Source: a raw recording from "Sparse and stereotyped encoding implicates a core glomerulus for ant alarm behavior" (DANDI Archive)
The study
The authors image odour-evoked calcium responses in the antennal lobe, the brain's first smell centre, of living clonal raider ants (Ooceraea biroi). They ask how alarm pheromones are represented across its glomeruli and how alike this is between individuals. Each recording tests one odour: an alarm pheromone, a general odorant or the paraffin oil control.

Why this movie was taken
It is one general-odorant trial of many, with undiluted isopropanol given from 2.3 to 7.3 s. The ant is a 91-98-day-old worker (ie1-DsRed, ObirOrco-QF2, 15xQUAS-GCaMP6s). GCaMP6s in olfactory sensory neuron axons brightens as calcium rises. Right antennal lobe by two-photon; up is lateral, right is anterior, but the picture may be rotated or mirrored. Left panel: fluorescence, dim planes brightened up to 5-fold. Right panel: largest dF/F among planes against the first two volumes, black 0% or less, white +150%; falls are not shown, and movement or depth drift can cause speckle, patches or bright edges. Both project 8 of 33 planes, 15 µm apart (35-140 µm deep), so depth is lost. Sideways shifts were cancelled per plane; bleaching was not corrected. 40 volumes, about 1.2 s apart, 0 to 47.18 s; 0.385 µm per pixel.

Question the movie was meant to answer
Does calcium in the sensory axons change around the isopropanol stimulus and, if so, where, when and for how long?

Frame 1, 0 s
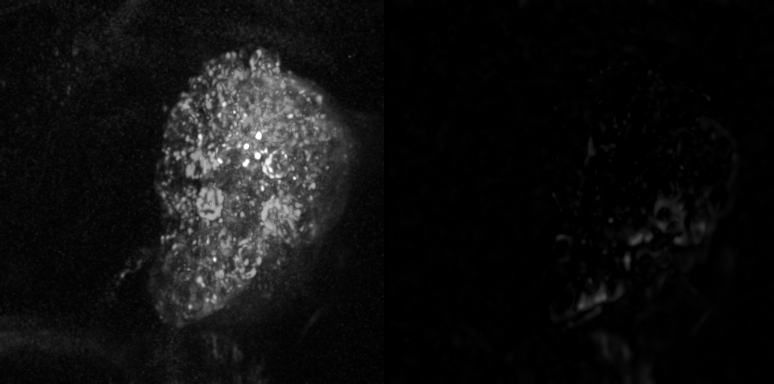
The antennal lobe receives the axons of olfactory sensory neurons whose cell bodies sit in the antenna. Most such neurons are known to rely on one odorant receptor type plus the co-receptor Orco, and neurons sharing a receptor converge on the same glomerulus, so an odour's identity becomes a pattern of active glomeruli. Clonal raider ants have about 500 of these. When an odour changes a neuron's firing, spikes reaching its terminals open calcium channels, and the calcium drives transmitter release onto projection neurons and local interneurons. GCaMP6s, expressed here only in Orco-positive neurons, reports that presynaptic step. Isopropanol, undiluted, will test which axons respond and for how long.

At 0 s the lobe is in its pre-odour state. Axon terminals fill it with resting fluorescence, with a few glomeruli standing out as rings or clustered patches, probably where axons branch around a glomerular rim. Their brightness mixes reporter abundance with resting calcium, so it does not by itself mark active neurons. Relative to baseline the lobe is almost silent. Weak patches in the presumably medial half and along the anterior edge reflect differences between the two baseline volumes, either small spontaneous fluctuations or slight tissue movement, and cannot be an odour response.

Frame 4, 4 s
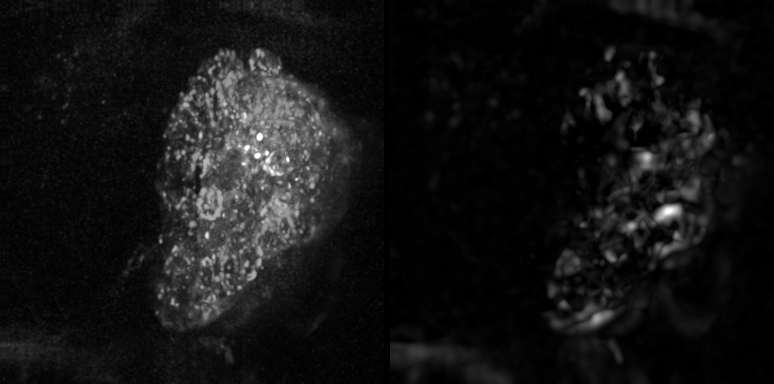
Isopropanol has been on since 2 s, and the lobe leaves its quiet baseline, though axonal calcium is probably only a small part of the change so far. It was nearly silent at 1 s. Weak, scattered rises appear in the first volume after onset, and by 4 s they are stronger and more widespread. The strongest is a compact, roughly glomerulus-sized patch in the presumably anteromedial lobe, with a weaker one nearer the centre. Yet the fluorescence of the lobe as a whole has hardly risen, which fits structures changing place better than many axons filling with calcium. Several fainter patches toward the posterolateral edge are also starting to brighten.

The brain seems to have shifted in depth: the clustered glomerulus on the presumably posterior side fades from view, the rings change shape, and tissue outside the lobe brightens too. The ant may have moved in reaction to the odour. Much of the patchwork and the bright medial rim could therefore be displaced tissue, and even the compact patch, beside a bright clustered glomerulus, needs to persist with a stable shape before it counts as a response.

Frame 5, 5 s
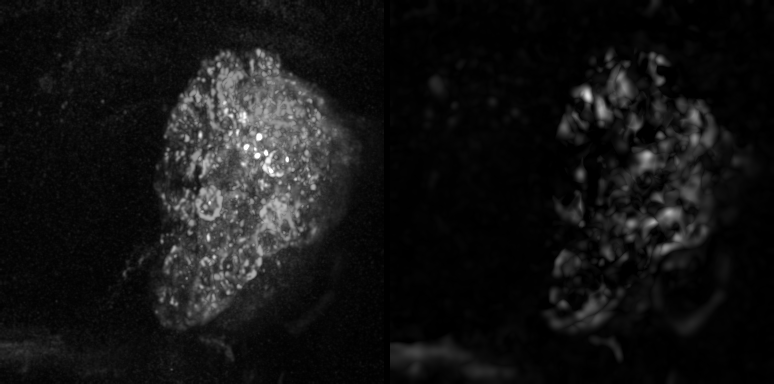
With isopropanol still flowing, calcium is probably now rising in some axons. Several patches toward the presumably posterolateral edge strengthen sharply, most of them about two- to threefold in one volume, and the fluorescence of that part of the lobe climbs to about 10% above its pre-odour level, having shown no rise at 4 s. The lobe matches its starting position no worse than a second ago, so displacement alone would hardly add light there, whereas spikes admitting calcium at receptor-matched terminals would.

Elsewhere the pattern rearranges. The compact anteromedial patch dims by about 40% while keeping roughly its place. Its axons could be adapting, or local GABAergic interneurons could be limiting calcium entry at their terminals, as is known in other insects, and GCaMP6s could follow such a fall, since it decays with a time constant near 0.7 s in mouse sensory neurons (PMC5898788). Displaced tissue is at least as likely, because a curved band beyond the medial edge, outside the glomeruli, also becomes clearer. The central patch holds its position and broadens slightly, with its cause still open.

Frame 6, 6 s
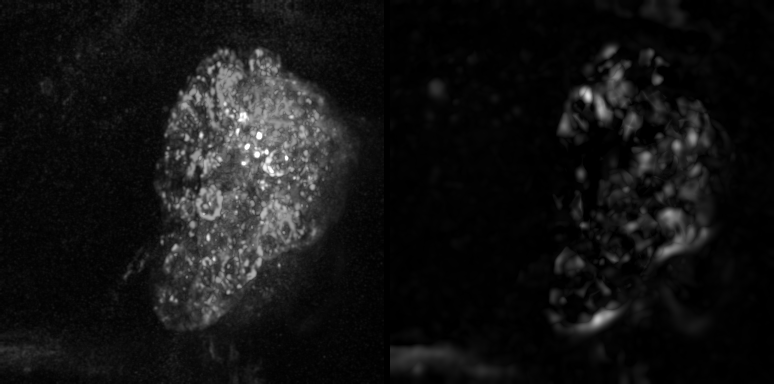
With isopropanol still on, the posterolateral axons keep their raised calcium: their patches hold place and strength, and the fluorescence there edges up to about 13% above its pre-odour level while medial structures keep shifting. Two small spots near the anterior edge strengthen clearly, a possible second set of recruited axons, though still too new to be sure.

The compact anteromedial patch stays in place for a third volume, filling out from an arch into a rounder, glomerulus-sized area, which weakens last second's suggestion of rapid adaptation or inhibition. Sustained calcium in one set of receptor-matched terminals, kept up by continued spiking, would look like this, and so would a bright glomerulus held at a new depth. The central patch also keeps its place but is weaker.

The brain's position is still changing. Strong gains trace the lobe's medial margin and its posteromedial tip as thin strips, while the curved band outside the lobe fades. Strips that follow a boundary and cross many glomeruli fit displaced tissue better than receptor-specific firing.

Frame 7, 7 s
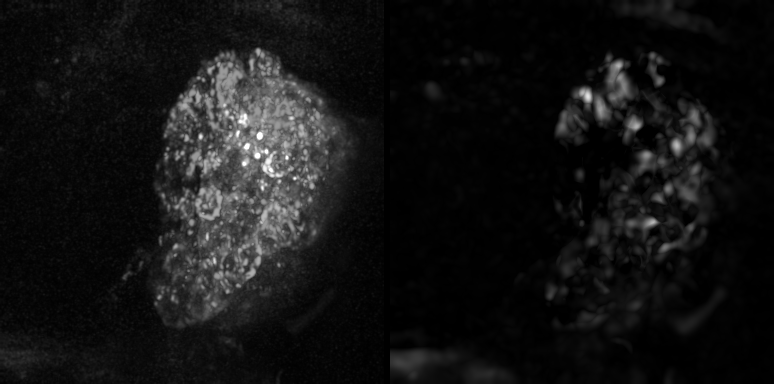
Isopropanol is just ending, and the anteromedial patch that seemed to hold its calcium collapses within one volume. The loss is not isolated: the strip along the posteromedial tip nearly vanishes, the medial rim thins to an arc, and the curved band outside the lobe returns. The patch also dimmed at 5 s when that band was clear, and filled out at 6 s when it faded. That alternation with tissue outside the glomeruli suggests a brain moving in depth, so my reading of sustained calcium there now looks weak. The new wedge between the lost patch and the lobe's centre is probably part of the same displacement.

The posterolateral patches keep their places and strength through this shift, with one at the lateral edge strengthening, and the two small anterior spots and one nearer the centre also hold or grow. Fluorescence across the posterolateral lobe stays about 14% above its pre-odour level. These are better candidates for isopropanol-driven axons. If they reflect firing, they should decline gradually now that the odour stops; a lasting new brain position would keep them bright. The central patch also stays, but is harder to judge.

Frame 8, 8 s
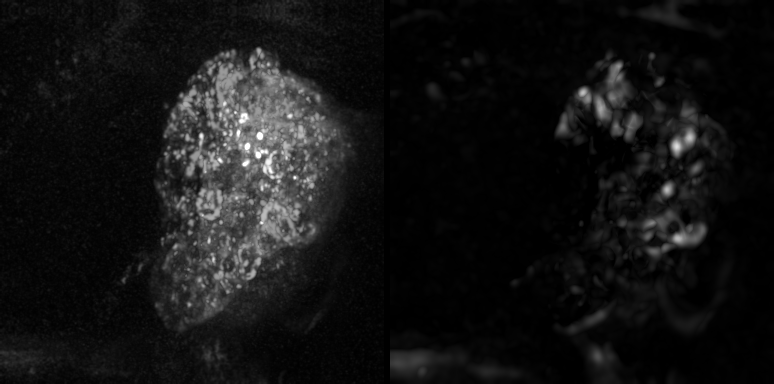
Isopropanol has just stopped, and the calcium signal in the most likely responding axons is near its height rather than decaying. The close pair of anterior spots and one spot nearer the centre have brightened in place volume by volume since 6 s and now approach double their baseline fluorescence. The posterolateral patches hold their places, some slightly weaker, and that part of the lobe is about 16% brighter than before the odour. A slow climb that ends just after the stimulus fits spiking axons filling with calcium, with odour perhaps outlasting the valve; structures swinging in depth would not be expected to climb so steadily.

Other changes still look like movement. The anteromedial patch returns as an arch within one volume, together with a strip at the posteromedial tip. The two were lost together at 7 s, so their joint return makes a brain swinging back in depth likelier than axons firing at odour offset. Tissue well outside the lobe on the medial side also brightens, and the wedge seen at 7 s fades. The central patch dims and changes shape, so it is less secure than I thought.

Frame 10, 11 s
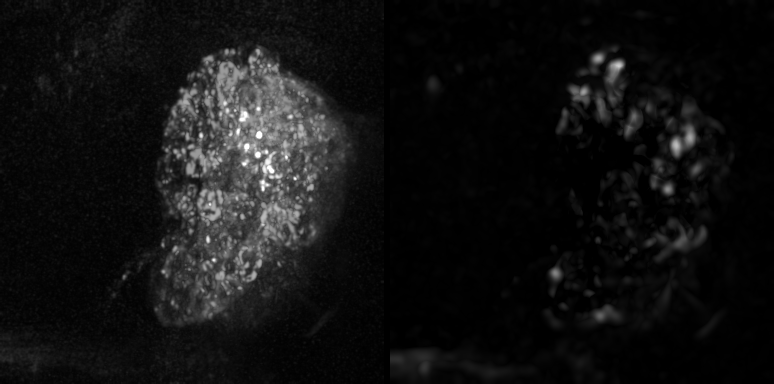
With isopropanol off for nearly 4 s, calcium is probably beginning to clear from the axons, while some of the widespread signal recedes because tissue moves back. The lobe as a whole lies no nearer its starting position than at 8 s, yet its fluorescence falls steadily and the posterolateral part eases from about 16% to 13% above its pre-odour level. Most posterolateral patches fade to around half of their peak, as clearing calcium would. The close pair of anterior spots peaks near 10 s and loses little by 11 s, making it the strongest candidate for sustained calcium, perhaps with lingering odour keeping those axons firing. The spot nearer the centre weakens by 11 s.

Movement continues too. The clustered posterior glomerulus that faded at 4 s fills out again, while the tissue and curved band outside the medial edge dim. The anteromedial arch holds at 10 s, then breaks into faint branching streaks by 11 s, as a new spot appears on the posterior margin. Of two compact spots at the lateral edge, one strengthens and the other appears abruptly at 10 s, after the odour, and both persist. Delayed activity or residual displacement could explain these.

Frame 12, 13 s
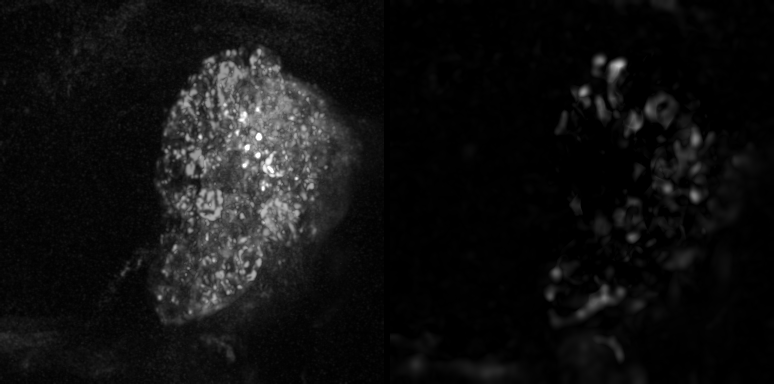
Almost 6 s after isopropanol ends, calcium continues to drain from the candidate axons, though movement makes the decline uneven. Fluorescence over the posterolateral lobe falls from about 13% to 6% above its pre-odour level between 11 and 13 s, and most patches there weaken further. The close anterior pair, which I called the strongest candidate for sustained calcium, fades too: one spot largely collapses between 12 and 13 s, while its partner survives dimmer and slightly shifted. The lobe lies as near its starting position at 13 s as at any time since the odour began, so part of that step may be the loss of displaced signal.

Other places exchange rather than decay, which favours a moving brain. The anteromedial arch regains a little strength at 12 s and is gone by 13 s, leaving only a faint haze, while a glomerulus-sized ring toward the anterolateral lobe goes from faint to clear. A ring could mean calcium in axons branching around one glomerular rim, but its late arrival alongside a new curved fragment outside the posteromedial lobe makes displacement likelier. A neighbouring anterior spot appears at 12 s and stays, and the two lateral-edge spots dip, then recover, so these show no simple calcium decay.

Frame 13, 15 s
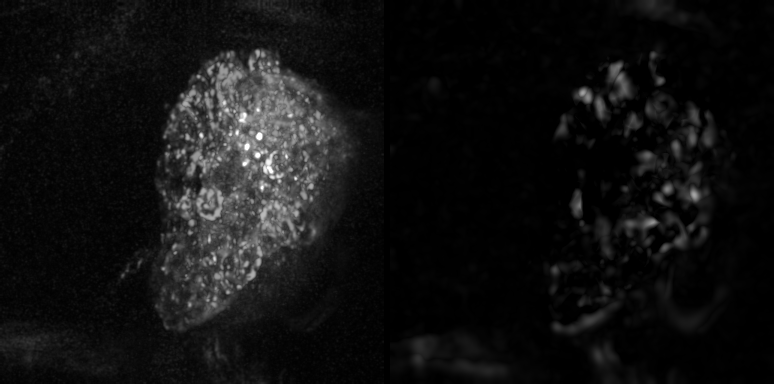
The axons' apparent activity changes places again rather than clearing, about 7 s after isopropanol stopped, and renewed brain displacement explains this better than new firing. The anterolateral ring that appeared last time has already faded to an outline, a short life that weakens any reading of it as a delayed, receptor-specific response. The clustered posterior glomerulus opens into a C-shaped rim, as if sectioned at another depth, and the tissue beyond the medial edge gains a curved band while the strip at the posteromedial tip becomes more continuous. New curved patches in the anteromedial lobe and a sliver along the posterior edge arrive with these changes, so they are probably displaced structure too.

One of the two lateral-edge spots is lost and the other breaks into dimmer patches, making delayed activity there less likely. Two compact anterior spots do keep their positions and much of their brightness, so lingering calcium remains possible, though unproven, in their axons.

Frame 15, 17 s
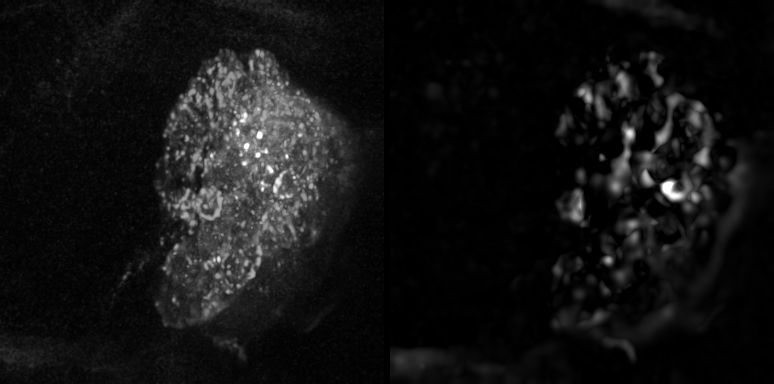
The antennal lobe makes its largest rearrangement since the odour, almost 10 s after isopropanol ended, and a jump of tissue at one depth explains this better than delayed firing. At 16 s the pattern was a dimmer version of that at 15 s; one volume later a crescent beside the lobe's anterior centre exceeds any other change. In the raw fluorescence, the bright C-shaped glomerulus there vanishes and a closely similar C appears about 9 µm away, mostly toward the medial side, while the bright points beside it and the ringed posterior glomerulus stay where they were. The crescent is therefore most likely a bright rim carried sideways onto tissue that was dim at baseline, not calcium entering its axons. A brief movement during the scan, or sideways motion left uncancelled at that depth, would do this.

The rest of the tissue agrees: long strips appear between glomeruli, a faint band spreads outside the anterior and medial margins, and the posterior outline becomes notched, while the fluorescence of the lobe as a whole does not rise. The close anterior pair continues its slow decline and the compact spot just beyond it hardly changes, so neither joins in a new burst.

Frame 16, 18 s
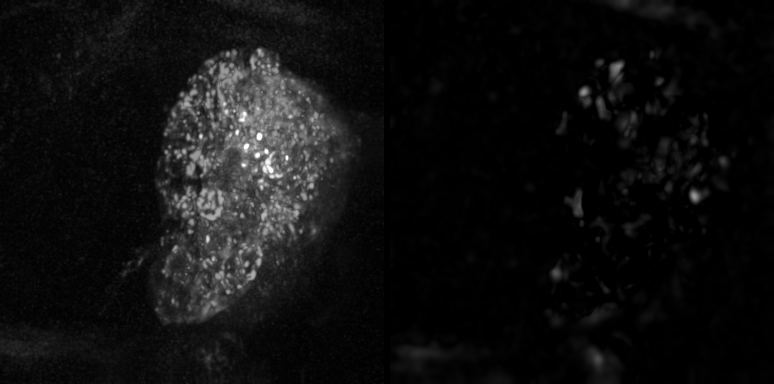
The lobe drops back almost to its pre-odour state in one volume, about 11 s after isopropanol ended, as the tissue that jumped at 17 s returns to its place. The crescent, the strips between glomeruli and the band outside the medial margin vanish together, while the bright C-shaped glomerulus is back in its earlier position and the C-shaped posterior glomerulus fills in. The crescent disappears completely just as the original structure is restored, so a burst of calcium there now looks unlikely.

With the lobe again close to its starting position, little raised calcium remains in the axons. The posterolateral patches have mostly sunk to under half of their height at 8 s and the close anterior pair to about a tenth, as expected if calcium had been clearing since the odour ended. A compact spot beside the lost crescent keeps its place, as does a lateral-edge spot. Residual calcium could persist there, but the patch outside the posteromedial lobe still changes shape, so the match in position is incomplete.

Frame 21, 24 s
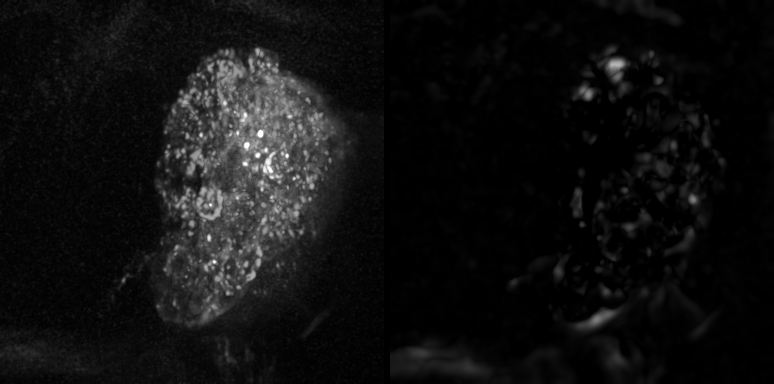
The antennal lobe stays close to its pre-odour state for another 6 s, with no sign of a new calcium response 11 to 17 s after isopropanol ended. The patches at the lateral edge hold their places but swing in shape and strength from one volume to the next: the larger one is stronger at 19, 22 and 24 s, weaker at 21 and 23 s. Tissue beyond the medial tip changes on the same alternating beat, so this is probably rhythmic brain movement or a small depth offset between successive volumes, not firing. My reading of the 4 to 8 s alternation as slow swings of the brain may need the same correction.

The compact anterior spot and an elongated posterior patch persist with little decay. Lingering calcium should have faded further, so a lasting positional offset is likelier, though sustained activity remains possible. By 23 s, faint rises spread through the anterior and medial lobe as the strip at the posteromedial tip strengthens, suggesting a slight new shift in depth.

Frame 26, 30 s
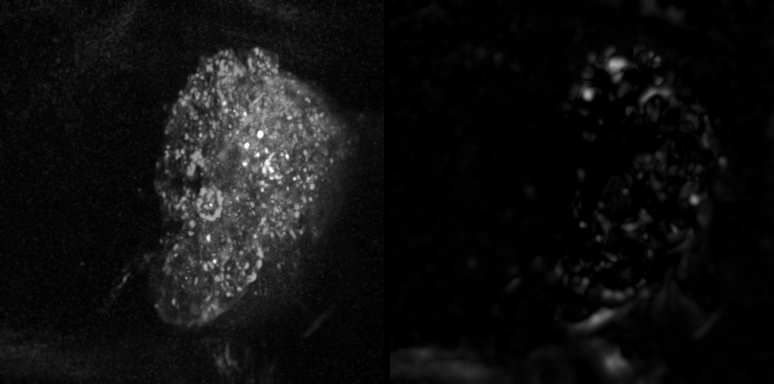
The antennal lobe remains near its pre-odour state, with no broad calcium rise 17 to 23 s after isopropanol ended. One local change lasts: an arch, barely hinted at earlier, becomes distinct at 28 s in the anterolateral lobe and is still there at 30 s. It could be spontaneous calcium in axons around one glomerular rim, but it lies about where the short-lived ring appeared at 13 s, so a rim re-entering the imaged depth is likelier than an odour response this late.

The larger lateral-edge patch holds through 28 s, fragments at 29 s and returns at 30 s, just as tissue beyond the medial tip fades and recovers. That supports brain movement, but not the regular volume-to-volume beat I proposed. The elongated posterior patch strengthens at 25 s, then nearly disappears by 30 s, so it was not simply clearing calcium. The compact anterior spot persists, most likely a lasting positional offset.

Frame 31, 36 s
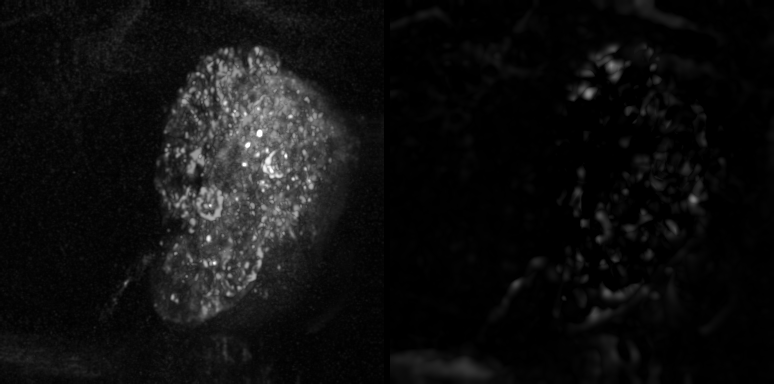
The antennal lobe still shows no broad calcium rise 23 to 29 s after isopropanol ended; it seems to move among a few recurring positions. The pattern at 33 s closely repeats that at 30 s, and 36 s resembles 31 s, including the tissue beyond the medial tip and the strand outside the posteromedial lobe. Axons firing independently would hardly restore a whole pattern together with structures outside the glomeruli. Body or muscle movements, or haemolymph pumping, may be shifting the brain.

The anterolateral arch nearly vanishes at 31 s, rebuilds to full strength by 35 s and fades again within a volume, so I was wrong to call it a lasting change; it is probably a glomerular rim crossing the imaged depth. An elongated anteromedial patch likewise peaks at 35 s and shrinks by 36 s. The lateral-edge patches fragment and re-form without steady decay. The compact anterior spot persists, a little dimmer by 36 s, which still fits positional offset better than calcium left from the odour.

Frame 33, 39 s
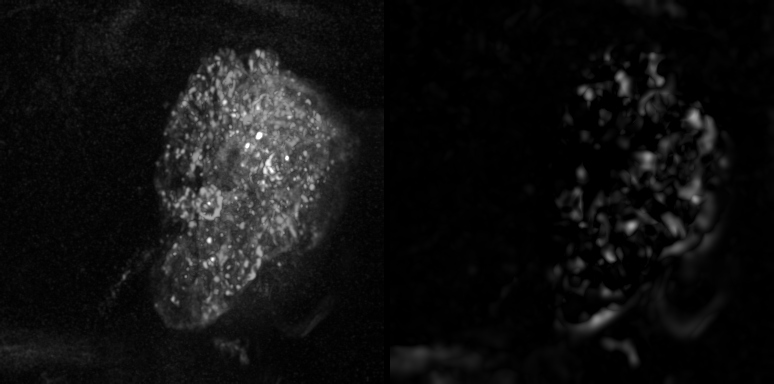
The antennal lobe leaves its near-baseline state again about 32 s after isopropanol ended, and an abrupt depth shift of the brain explains this better than a spontaneous burst in many sets of axons. Little changes at 38 s, apart from the anterolateral arch re-forming and the strip at the posteromedial tip strengthening. One volume later, patches brighten across the anterior and medial lobe, long strips follow its anterior and medial margins, and the curved band outside the medial edge returns. In the raw fluorescence the bright clustered glomerulus near the anterior centre changes shape and a point beside it brightens, while the lobe as a whole gains almost no light.

This is a useful comparison for the odour period. The central patch, the bright medial rim and the outer band return much as at 4 to 8 s, so those can arise without odour. Most of the broad posterolateral patches and the close anterior pair stay faint, and the general rise in fluorescence is missing, so displacement of this kind does not account for them. That strengthens the case that isopropanol raised calcium in those axons. The compact anterior spot survives, now joined by a wedge of signal, so it may be shifting structure.

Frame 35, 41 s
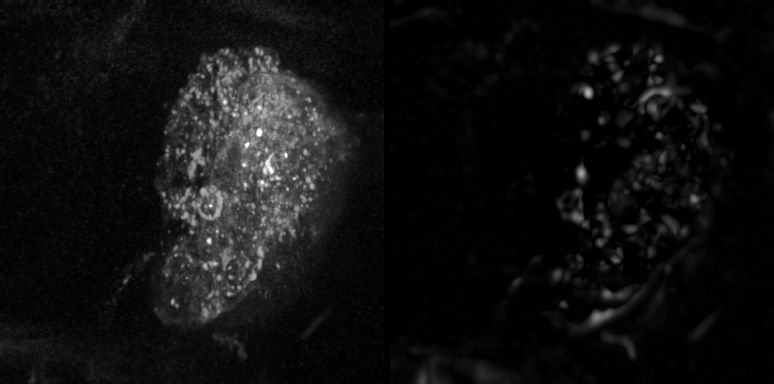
The antennal lobe does not return to its near-baseline state 33 to 34 s after isopropanol ended; it settles into another position, with less widespread signal. By 40 s the patches along the anterior margin, the one near the anterior centre and the curved band outside the medial edge fade together within one volume. Because the band lies outside the glomeruli, that joint loss supports the displacement reading at 39 s.

Other structures come in as those leave. A ring of gain strengthens over a cluster of small terminals just posterior to the ringed posterior glomerulus, and a compact spot brightens at the medial end of the clustered glomerulus nearby. The ringed glomerulus itself shows little gain apart from points inside and at its edge, so its axons are not broadly active. The anterolateral arch sharpens and holds, and long strands appear outside the medial and posteromedial lobe. Calcium in these terminals could contribute, but the strands outside the glomeruli favour moved tissue. The compact anterior spot persists, still best explained by positional offset.

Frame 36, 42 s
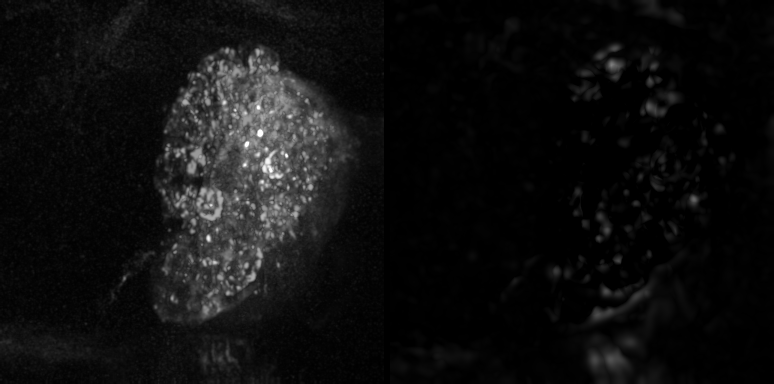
The antennal lobe falls back toward its near-baseline state about 35 s after isopropanol ended, most simply because the brain has returned closer to its starting depth. The ring of gain just posterior to the ringed glomerulus collapses to fragments and the compact spot at the nearby clustered glomerulus disappears within one volume, while the cluster near the anterior centre re-forms. The complete loss of the spot together with the ring and several other patches points to moved structure, so firing in the axons of those terminals now looks unlikely.

The anterolateral arch loses its sharp curve and becomes a broken ring, another section through what is probably the same glomerular rim. The strands outside the medial lobe shrink, but tissue beyond the medial tip brightens into stripes, suggesting it was moving during the scan. Lateral-edge patches again swap shapes, and the compact anterior spot persists, dimmer, so a small offset probably remains.

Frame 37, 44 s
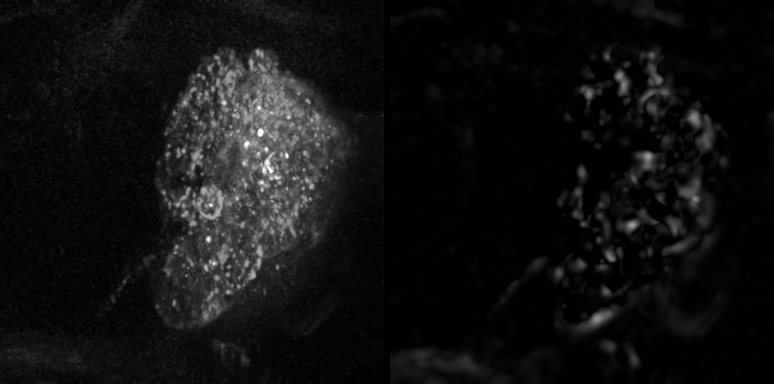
The antennal lobe leaves its near-baseline state again, about 36 s after isopropanol ended, and another abrupt depth shift of the brain explains this better than simultaneous firing in many sets of axons. Within one volume, patches spread through the anterior and medial lobe, long strips follow its anterior margin and a curved band returns outside the anteromedial edge, in nearly the same pattern as at 39 s. The strand beyond the posteromedial lobe also lengthens, and none of this tissue belongs to a particular glomerulus. The lobe's total fluorescence does not rise.

In the raw fluorescence, the ringed posterior glomerulus shows a thinner ring around small central spots, and the cluster near the anterior centre becomes a streak, as if both were cut at another depth. The strongest new patch, just posterior to that streak, could include calcium in its axons, but it arrives with everything else, as it did at 39 s. The anterolateral arch re-forms from its broken ring. The compact anterior spot brightens and gains an adjoining wedge, as at 39 s, which again suggests shifting structure.

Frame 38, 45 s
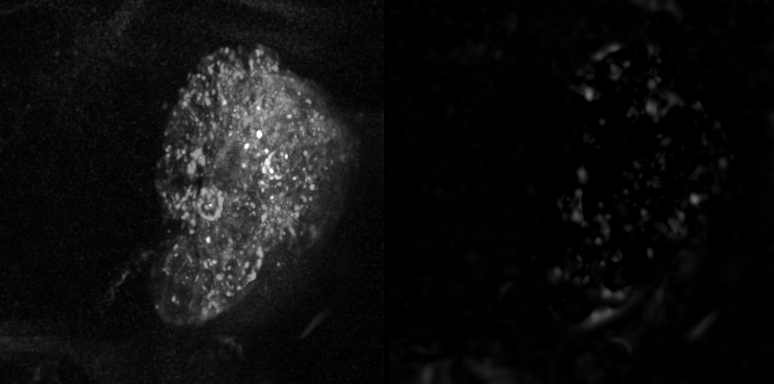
The antennal lobe drops back toward its near-baseline state within one volume, about 38 s after isopropanol ended, most simply because the brain has returned close to its starting depth. The strongest patch of 44 s, just posterior to the anterior centre, all but vanishes together with the anterior patches, the margin strips and the curved band outside the lobe. GCaMP6s in separate sets of axons would rarely clear so fast and so jointly, so a calcium burst in that patch now looks unlikely.

The raw fluorescence agrees: the cluster near the anterior centre re-forms from its streak, the ringed posterior glomerulus regains a thicker rim, and a bright cluster just lateral to it comes back into view. The return is incomplete, since the anterolateral arch breaks into patches and a new streak lies beyond the medial edge, outside any glomerulus. The compact anterior spot loses its wedge but persists, as a small lasting offset would predict; weak sustained calcium there cannot be excluded.

